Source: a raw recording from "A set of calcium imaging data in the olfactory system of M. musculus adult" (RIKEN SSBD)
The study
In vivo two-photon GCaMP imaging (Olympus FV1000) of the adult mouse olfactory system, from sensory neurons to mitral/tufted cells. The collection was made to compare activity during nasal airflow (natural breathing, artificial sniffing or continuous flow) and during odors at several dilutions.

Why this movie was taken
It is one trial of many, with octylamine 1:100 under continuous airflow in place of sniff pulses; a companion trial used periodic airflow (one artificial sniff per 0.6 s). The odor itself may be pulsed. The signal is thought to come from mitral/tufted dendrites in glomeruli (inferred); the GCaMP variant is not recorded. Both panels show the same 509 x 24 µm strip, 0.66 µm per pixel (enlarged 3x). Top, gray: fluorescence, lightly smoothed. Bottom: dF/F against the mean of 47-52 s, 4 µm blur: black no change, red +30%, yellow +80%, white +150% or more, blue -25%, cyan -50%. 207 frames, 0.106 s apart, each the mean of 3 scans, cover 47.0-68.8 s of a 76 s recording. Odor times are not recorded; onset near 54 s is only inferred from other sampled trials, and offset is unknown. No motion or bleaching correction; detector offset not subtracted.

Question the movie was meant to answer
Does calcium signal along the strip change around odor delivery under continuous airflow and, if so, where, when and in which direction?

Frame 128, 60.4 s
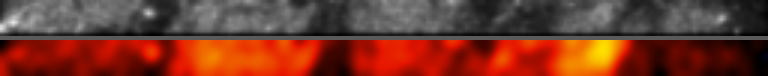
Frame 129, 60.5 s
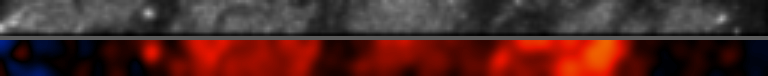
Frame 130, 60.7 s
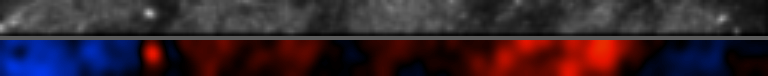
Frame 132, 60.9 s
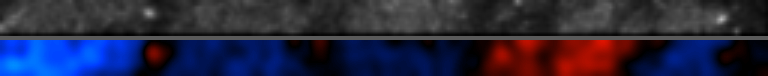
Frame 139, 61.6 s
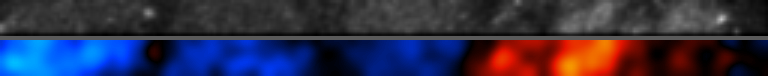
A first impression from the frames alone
After the last volley both glomeruli seem to fall in one smooth decay to floors below rest, with no pause at baseline. Levels from the notes for the end glomerulus are about +18% (60.4 s), 0 (60.5 s), -13% (60.7 s), -26% (60.9 s) and -31 to -33% by 61.2 s. Measured from that floor, this is close to a single exponential of about 0.2-0.25 s. The neighbour (about 40%, 20%, 3-7%, -5 to -8%, then -15 to -16%) fits a similar time constant with a shallower floor. In phase with earlier cycles, the 60.5 s frame should already have caught the start of the next rise. If this holds, the undershoot needs no second, delayed inhibitory event: drive is lost, including the tonic part, as soon as the last volley ends. The floor would then estimate how much resting calcium depends on ongoing drive, and it is deepest in the glomerulus that follows airflow most strongly in the companion trials. Inhibition already active during the odor could give the same curve. The fit uses few, approximate points.

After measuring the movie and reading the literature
Smell signal falls straight past its resting level
In both trials with continuous airflow, when a pulsed odor ended, calcium in two glomeruli (odor-input units) of a mouse's olfactory bulb fell in one smooth curve to below its resting level without pausing there; what pulls it down was not tested.

What would show the cause could not be run: there is no recording of sensory axons, glutamate, inhibition or airflow, and no unaveraged scans. The cause of the dip is therefore untested, and one further test, on the gaps between volleys, came out mostly against my first reading.

During odor these glomeruli fire calcium volleys about every 0.6 s. After the last volley, the end glomerulus and its neighbour fall below rest in one smooth curve. Decoded colour values for the end glomerulus are +19, +1, -12, -20, -25, -29, to -32%, and for the neighbour +41, +20, +6, -3, -8, to about -16%. This holds in 4 of 4 glomerulus-trials (two glomeruli, two continuous-airflow trials), with tau 0.22-0.24 s and R2 above 0.998. Motion is small and parts of the end glomerulus fall together.

The curve does bound timing. If drive first rested at baseline and something else pulled it down later, that later event must have come before fluorescence reached rest in 16 of 16 fit windows; longer delays are recovered when simulated. Windows that start while the volley is still ending prefer a 0.10-0.25 s delay, so 'no delay' means within the time the volley takes to end. Three-scan averaging would hide a pause under 0.1 s, but cannot make the dip. Tau and floor are not absolute, since indicator nonlinearity shifts both.

So a late second event is not needed in the continuous trials. That does not show that tonic drive is lost: inhibition already active would look the same. In the periodic trials the end glomerulus is smooth in 2 of 2, but the neighbour has a late shoulder in one and is undecided in the other. In both, airflow pulses continue in G3 while the end glomerulus shows little or none for about 1-1.3 s, a loss of response whose site is unknown.

I withdraw the claim that below-rest drive is already there between volleys. Gaps beyond pre-odor noise fall from 14 of 18 to 1 of 18 as tau goes from 0.22 to 0.15 s, and are 0 of 18 in the periodic trials.

Two of the first reader's points fail or weaken. Floor depth does not follow airflow sensitivity: G3 is as airflow-driven as the end glomerulus with less than half the floor. The 60.5 s frame is at the expected trough, so the missing rise is clear only from 60.65 s.

The nearest paper opened, PMC13066794, already reports suppression of odor-activated mitral/tufted glomeruli after odor ends. What is left is a timing bound in two glomeruli. The likely source paper could not be read.

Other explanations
1. Inhibition or intrinsic post-burst suppression already active when the volley ends. Same curve; not tested. About 45% as a contributor.
2. Adapted or silenced sensory neurons (loss of tonic and airflow drive). For: airflow pulses missing in G1 while present in G3, 2 of 2 periodic trials. Not tested directly; the same loss could arise from inhibition. About 50% as a contributor; overlaps with 1.
3. A separate event arriving after the trace has reached rest. Against: 0 of 16 windows allow it in the continuous trials. For: the shoulder in G2 in Per32, though it coincides with an airflow pulse in G3. Under 10% for the continuous trials; open for periodic G2.
4. Airflow itself drops at odor offset. For: G1, G2, G3 and G5 all dip in continuous trials. Against: airflow pulses continue in G3 in periodic trials; airflow was not recorded in the continuous trials. About 15%.
5. Motion, bleaching, display or averaging. Under 3% for the dip: replicate agrees, both panels agree, signal recovers above rest. The 3-scan mean (0.106 s) and light smoothing cannot create a below-rest level, and simulated averaging of a one-step drop stays one exponential; but they would hide a pause shorter than about 0.1 s. The excerpt (47-68.8 s) does not affect the fall. Indicator nonlinearity could change tau and floor (fit tau 0.16-0.24 s for a true 0.22 s), so neither is an absolute value.
6. Floor depth follows airflow sensitivity. Against: G1 and G3 have similar airflow modulation (0.29-0.32 and 0.32-0.35), but continuous floors of -51 to -52% and -21 to -24%; G2, at 0.11-0.15, reaches -29 to -31%. Not supported.

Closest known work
Nearest: PMC13066794 (opened, passages). Mitral/tufted glomeruli in Thy1-GCaMP6f mice: odor-activated glomeruli are suppressed after odor ends, ON and OFF patterns anticorrelated; authors favour circuit causes over sensory adaptation alone. Same: post-odor suppression of responders. Differs: 5-s odors, no controlled airflow, and no fit of the offset decay in the passages read. Left as new: only the timing bound, that drive is below its pre-odor level before fluorescence reaches rest, in two glomeruli.
PMC8059884 (opened, passages): suppressive calcium responses usually accompanied by glutamate suppression, read as reduced excitatory drive. Same idea as drive loss; the passages read do not treat a post-odor decay through rest.
PMC13116878 (opened, passages): resting glomerular calcium depends on sensory spiking and airflow; no odor-offset analysis in the passages read.
PMC6597857 (opened, passages): inhalation-linked suppression below baseline, rare at low rate.
PMC7335155 (opened, passages): odor antagonism in sensory neurons; a different effect.
PMC4585128 (abstract opening only): habituation after 30-s odor; title gives reduced peripheral input.

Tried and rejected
Below-rest drive between volleys, kept in my first draft as the main point, now withdrawn to the novel case: it depends on tau, which comes from the final decay, and the pre-odor null removes it in the periodic trials. It is not specific to G1 at tau 0.22 s by sign alone: G2 7 of 9 and 7 of 9, G5 9 of 9 and 9 of 9 gaps below zero in the two continuous trials, although few of these exceed the null. A nonlinear indicator with drive never below rest in the gaps gives slightly negative values by itself (means -1 to -11, lowest -27). In Con30 G1 the earlier decays also lie above the last one in their lower half (+14), against -0.4 in Con29.
Floor depth against airflow sensitivity: failed. Comparing tau above and below rest: too few points. Between-trial sideways shift of 6-18 enlarged px (about 1-4 µm) is too small to mix ROIs.
Could not be run: unaveraged scans, sensory-axon or glutamate imaging, pharmacology, airflow trace.

